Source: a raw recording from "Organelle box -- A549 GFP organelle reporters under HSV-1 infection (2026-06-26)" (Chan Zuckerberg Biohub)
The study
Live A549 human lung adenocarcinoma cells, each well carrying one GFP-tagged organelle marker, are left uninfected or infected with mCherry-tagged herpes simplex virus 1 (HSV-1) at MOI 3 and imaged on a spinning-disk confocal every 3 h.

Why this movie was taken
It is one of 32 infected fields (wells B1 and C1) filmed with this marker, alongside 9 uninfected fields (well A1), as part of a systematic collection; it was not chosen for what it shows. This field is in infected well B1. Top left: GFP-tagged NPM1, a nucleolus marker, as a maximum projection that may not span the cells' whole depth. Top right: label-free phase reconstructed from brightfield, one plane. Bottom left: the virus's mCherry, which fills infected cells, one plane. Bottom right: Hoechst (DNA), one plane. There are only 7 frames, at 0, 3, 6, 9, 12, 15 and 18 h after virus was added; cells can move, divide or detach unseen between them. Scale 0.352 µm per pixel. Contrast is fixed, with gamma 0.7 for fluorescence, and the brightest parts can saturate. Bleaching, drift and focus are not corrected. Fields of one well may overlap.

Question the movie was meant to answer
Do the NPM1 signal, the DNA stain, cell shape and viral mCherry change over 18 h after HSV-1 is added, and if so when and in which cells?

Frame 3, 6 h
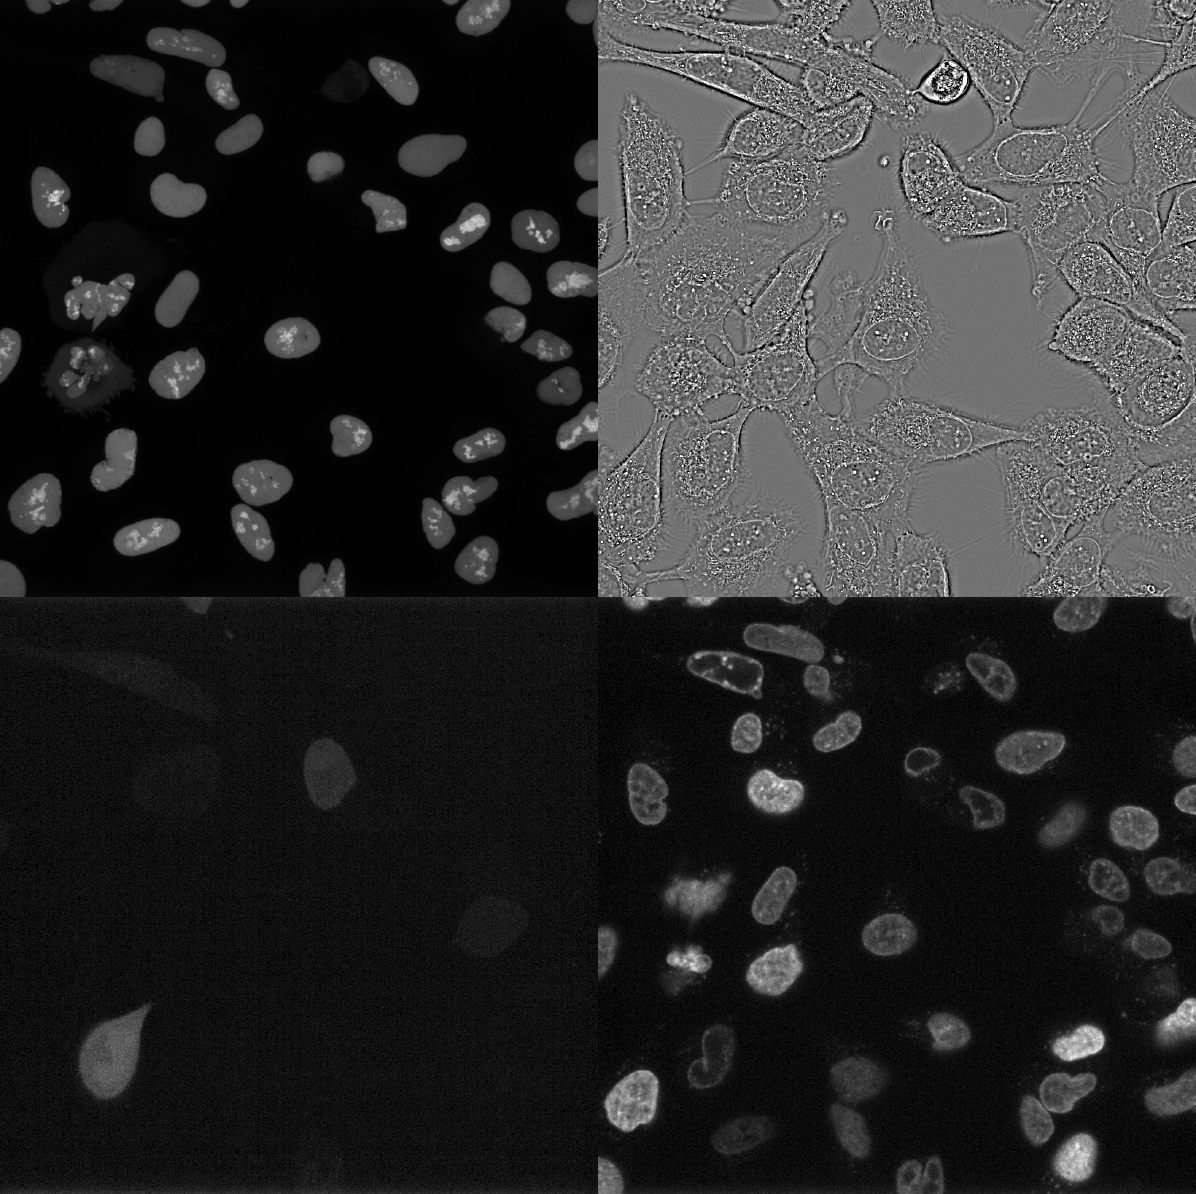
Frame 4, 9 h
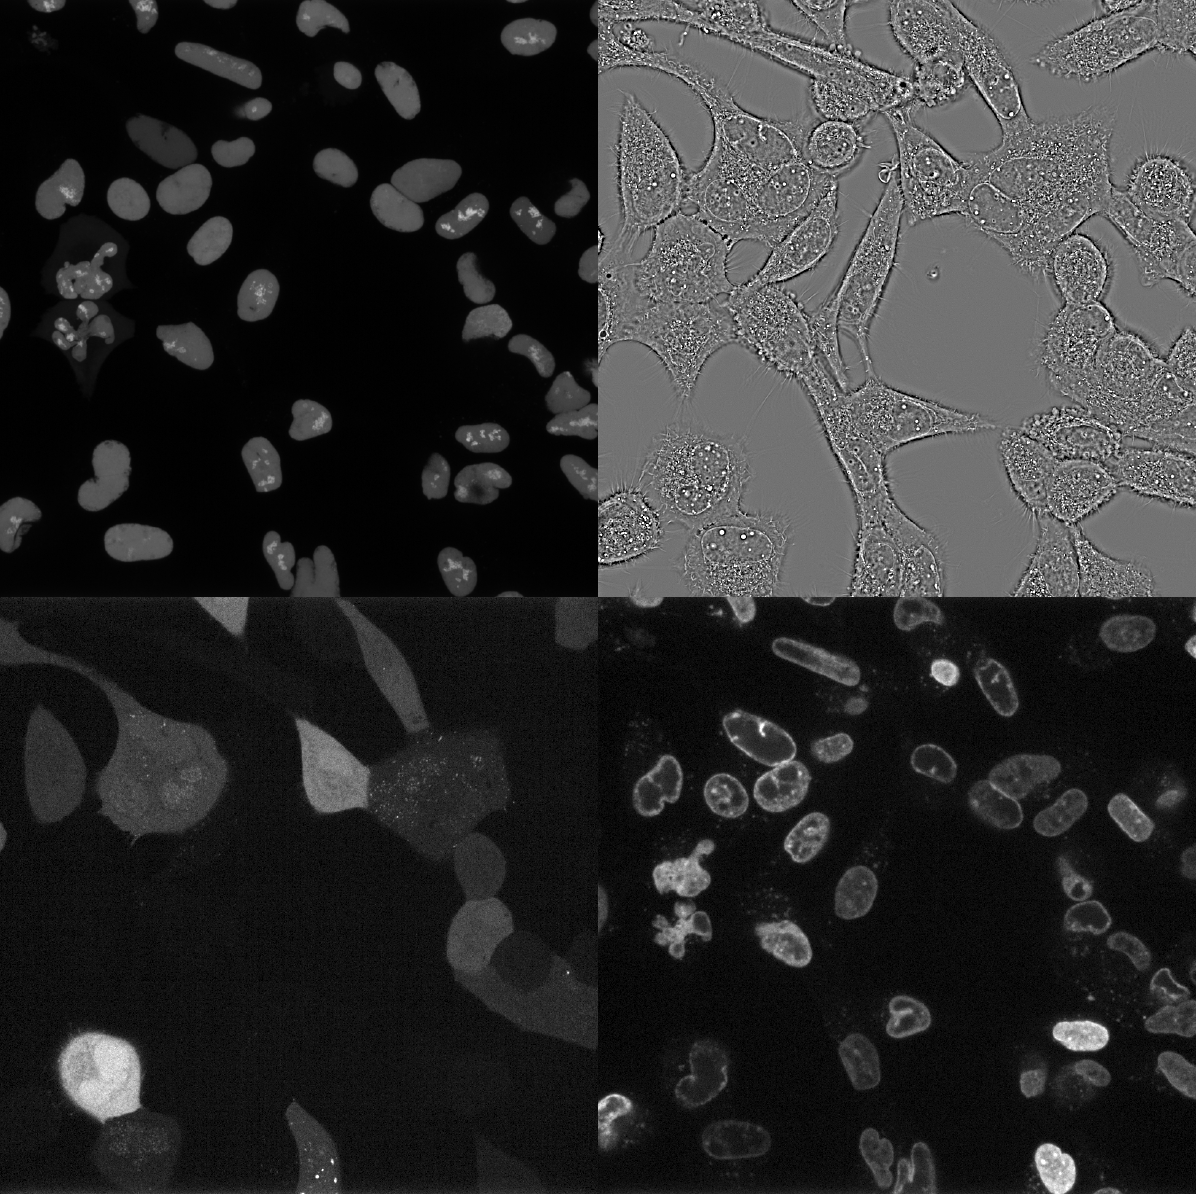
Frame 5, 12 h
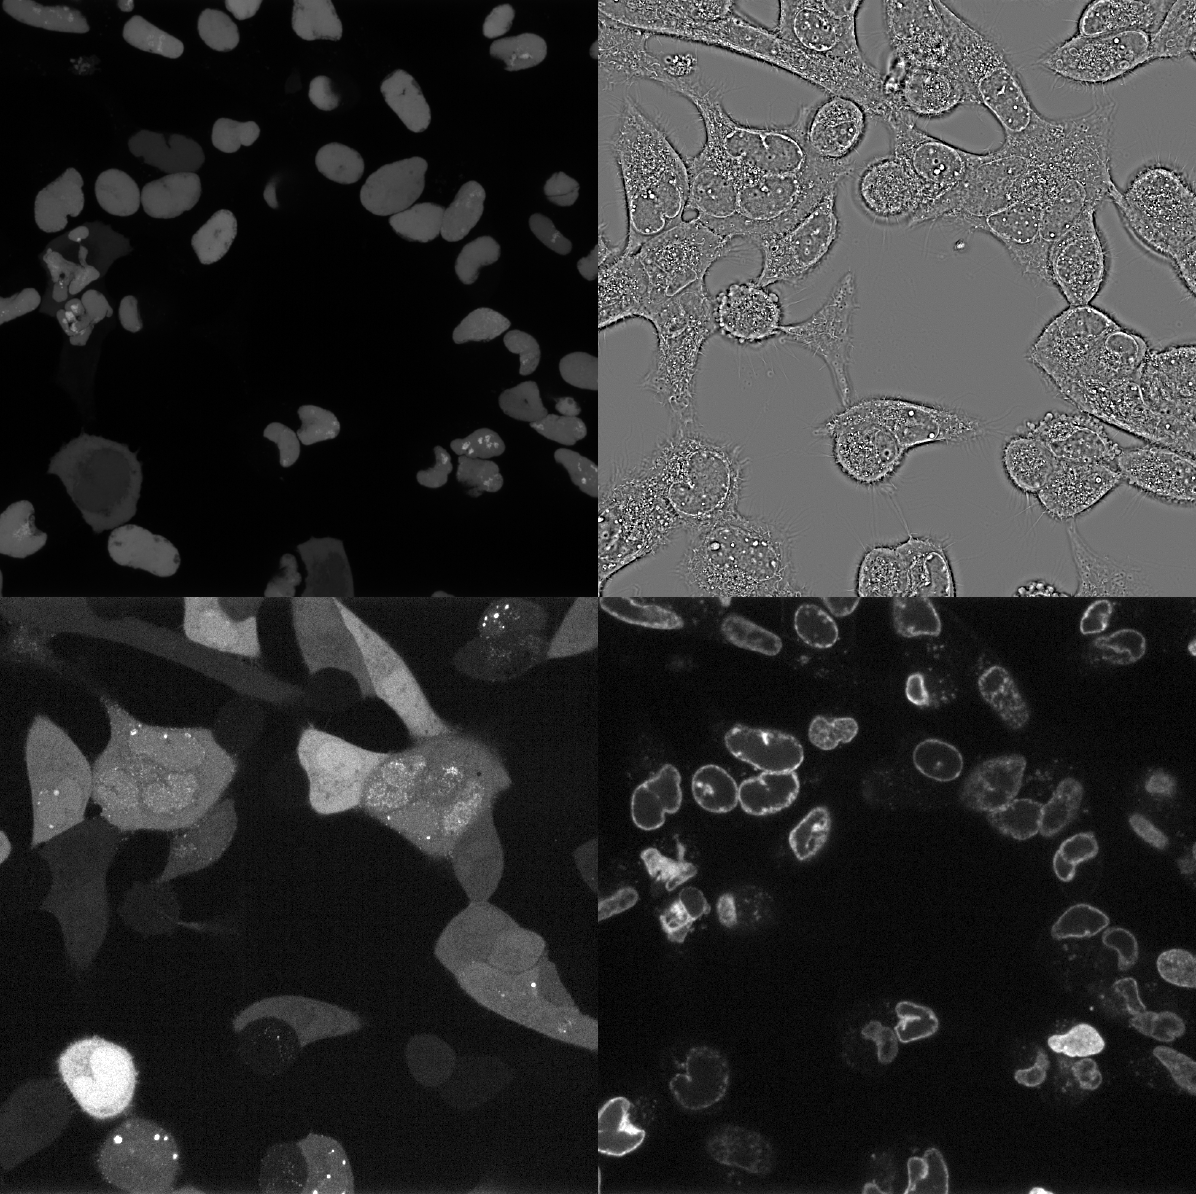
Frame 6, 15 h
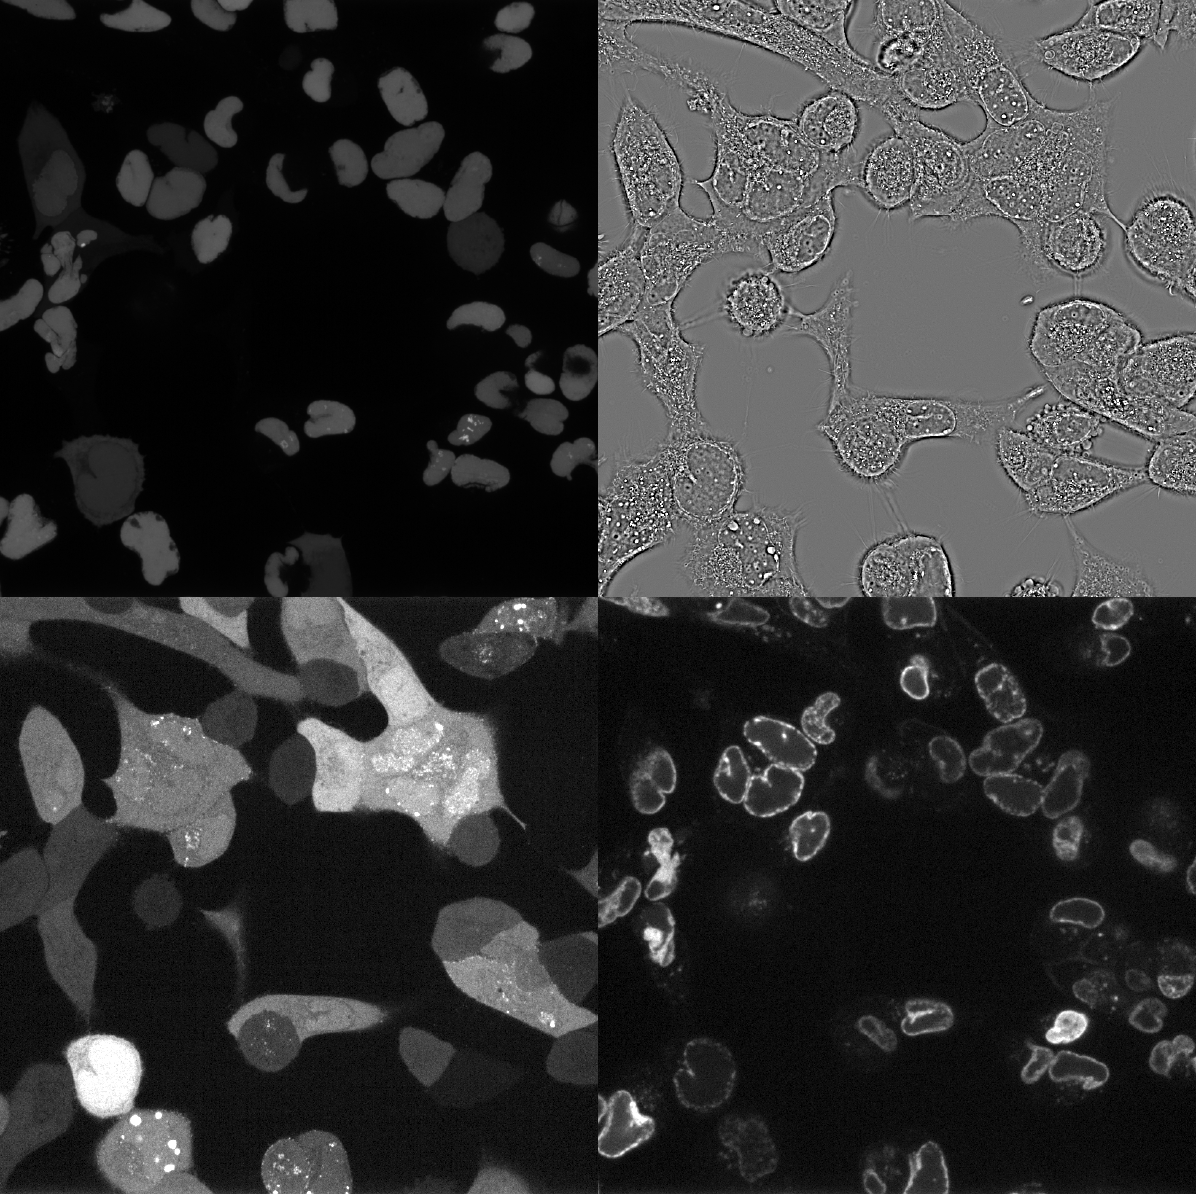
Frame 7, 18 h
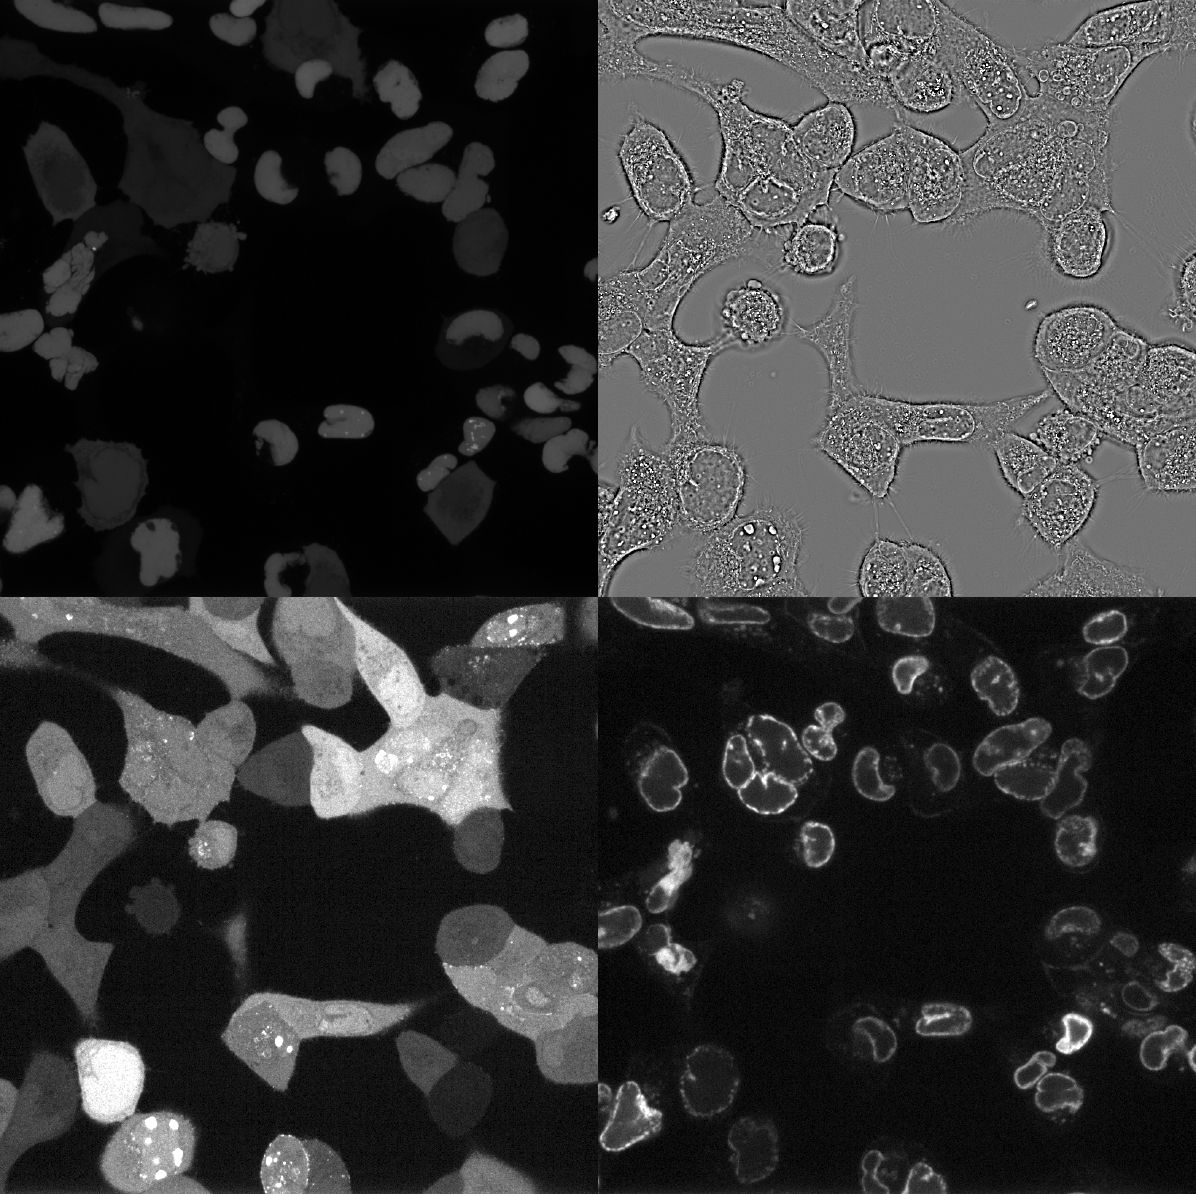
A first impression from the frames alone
Late, cell-wide release of NPM1 from nuclei, uncoupled from viral reporter brightness. Seen: between 15 and 18 h all the nuclei of the long-tailed cell lose their NPM1 contrast together and the protein fills one cytoplasm, while their DNA rims persist. The lens-shaped cell passes through an intermediate state at 15 h. Some weakly mCherry-positive cells also release NPM1, yet the brightest multinucleate cell keeps it nuclear. Known: NPM1 shuttles, and HSV-1 disperses it from nucleoli. Inference: this is a second step, separate from nucleolar dispersal and set by a cell-wide switch (transport failure, envelope permeability or a viral late function) rather than by reporter dose. Synchrony among nuclei in shared cytoplasm favours a cytoplasmic trigger over independent nuclear ruptures.

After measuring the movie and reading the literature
Some infected nuclei abruptly lose NPM1 to cytoplasm
Late in herpes simplex infection a minority of nuclei (22 of 181 outlined nuclei at 18 h) have spilled the protein NPM1 into the cytoplasm without any sign of cell division, and in two of four multinucleate cells looked at closely the nuclei did not spill together.

What is untested comes first: without an inert NLS reporter, a lamin or pore marker, a cleavage assay and faster imaging, these movies cannot say how NPM1 leaves the nucleus.

That it leaves is clear. HSV-1 is known to disperse NPM1 from nucleoli. Here a second step follows in a minority of cells. In the long-tailed cell, apparently formed by fusion between 6 and 9 h, three nuclei read 45, 171 and 124 at 15 h over nearly empty cytoplasm, and nuclei and cytoplasm all read 38 at 18 h. The lens cell passes through an intermediate. DNA rims survive.

At 18 h, 22 of 181 infected nuclei had released, in all four infected fields, against 1 of 92 in two uninfected fields (p=0.0009). At 15 h the difference was not significant (11/175 v 2/83). Control cells with GFP-filled cytoplasm were dividing or freshly divided.

Brightness: the broad bright multinucleate cell kept its NPM1, but the brightest cell, a uninucleate one, was among the earliest to release. mCherry does not separate released from retained nuclei at 18 h (AUC 0.50) but leans that way earlier (0.81, n=5; 0.75, n=11), so infection age stays possible.

Trigger: of four multinucleate releasing cells looked at closely, two released all nuclei within one 3 h gap and two, both in field_C_1_12, did not. In B one nucleus fell from 187 to 81 beside a neighbour steady at 145; in A two profiles fell by over half while a third went from 136 to 158. Cytoplasm brightened faintly across each mCherry outline. This contradicts a uniform cell-wide switch in those two cells only; it does not exclude one elsewhere. A is weaker than B, because its mCherry saturates and one nucleus was out of focus at 12 h.

Could the processing have made this? Maximum projection can lay an overlapping cell's nucleus over a released cell, which would mimic discordance in A or B, and extra cytoplasm above a nucleus could shift ratios. It cannot fill a whole cell outline with GFP, or hide released cytoplasmic GFP in the broad cell. Display gamma was undone; neighbours in the same frame rule out bleaching.

My inference is nuclear barrier failure (about 50%), as published from fixed HSV-1 cells. Against a plain leak, 13 of 22 released objects have at least as much GFP outside as inside, and the long-tailed cell gave no early cytoplasmic signal. Re-import by intact nuclei is weakly supported: A's rose, B's did not. A cytoplasmic switch, tag cleavage, altered transport and early dying remain open.

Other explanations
(a) Cell-wide cytoplasmic switch or import failure: about 20%. For: 2 of 4 multinucleate cells released together. Against: 2 of 4 did not, and 3 h sampling cannot show synchrony.
(b) Cleavage or degradation of NPM1-GFP freeing a small GFP piece: about 15%. Even filling fits; nucleus-specific differences need a nucleus-specific protease. Integrated GFP in the long-tailed cell fell 570k to 358k, which would fit loss, but a maximum projection does not conserve totals.
(c) Altered NPM1 export, import or cytoplasmic binding: about 15%. For: ratios above 1. Against: abruptness and differences between nuclei.
(d) Mitosis: rejected for late infected cells (interphase DNA rims), and accounts for control events.
(e) Dying cells: not excluded for rounded or blebbing releasers; whole-cell lysis is unlikely as mCherry stays.
(f) Infection age or dose: not excluded, and partly supported. mCherry AUC 0.81 at 12 h (n=5), 0.75 at 15 h (n=11), 0.50 at 18 h (n=22). Earlier mCherry of nuclei released at 18 h: 144 v 79 at 12 h, p=0.08 (12 v 47 linked). One of 26 nuclei with mCherry above 500 had released at 18 h.
(g) Projection, bleaching or saturation: cannot make cytoplasm rise while its nucleus falls; see full report for what projection can do.

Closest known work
Nearest by likely mechanism: PMC6584977 (opened; abstract, introduction and methods passages): late HSV-1 impairs nuclear pores and envelope, less so without Us3; fixed Vero cells at 9-24 h. Left as new: a host nuclear protein seen leaving live infected interphase nuclei, and nuclei differing within one cell.
PMC3019417 (opened; abstract only exists): UL24-dependent redistribution of B23/NPM1. Same protein and virus; no abrupt cell-wide release described.
PMC8146395 (opened, passages): cites envelope breakdown in pseudorabies virus and egress by defective pores; envelopment/de-envelopment is the dominant route.
PMC8706699 (opened, passages): egress and syncytial mutations; no leakage in passages read.
PMC10535440 (opened, passages): UL24 shuttling and syncytia; cites B23 dispersal.
PMC6107581 (not opened; abstract): ESCRT-III and inner nuclear membrane integrity in HSV-1.
PMC4962089 (not opened; abstract): live nuclear ruptures in lamin A/C-deficient cells; similar readout, no virus.

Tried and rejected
First segmentation used wrong panel offsets, corrected with zero residual shift. Integrated GFP (570k to 358k) was set aside because a maximum projection does not conserve totals. mCherry nucleus/ring ratio as a permeability test was null (15 h 1.15 v 1.05, p=0.13; 18 h 1.12 v 1.06, p=0.17), and mCherry is small enough to make it uninformative. The 15 h comparison with controls was not significant (11/175 v 2/83, p=0.23). The long-tailed cell's dim nucleus was already dim at 9 h without visible cytoplasmic GFP, so it is not used as evidence of a leak. Hand-placed cytoplasm points missed the bottom-left cell or fell on nuclei or neighbours; rings and masked medians were used instead. A few early infected-field hits were mitotic or debris.

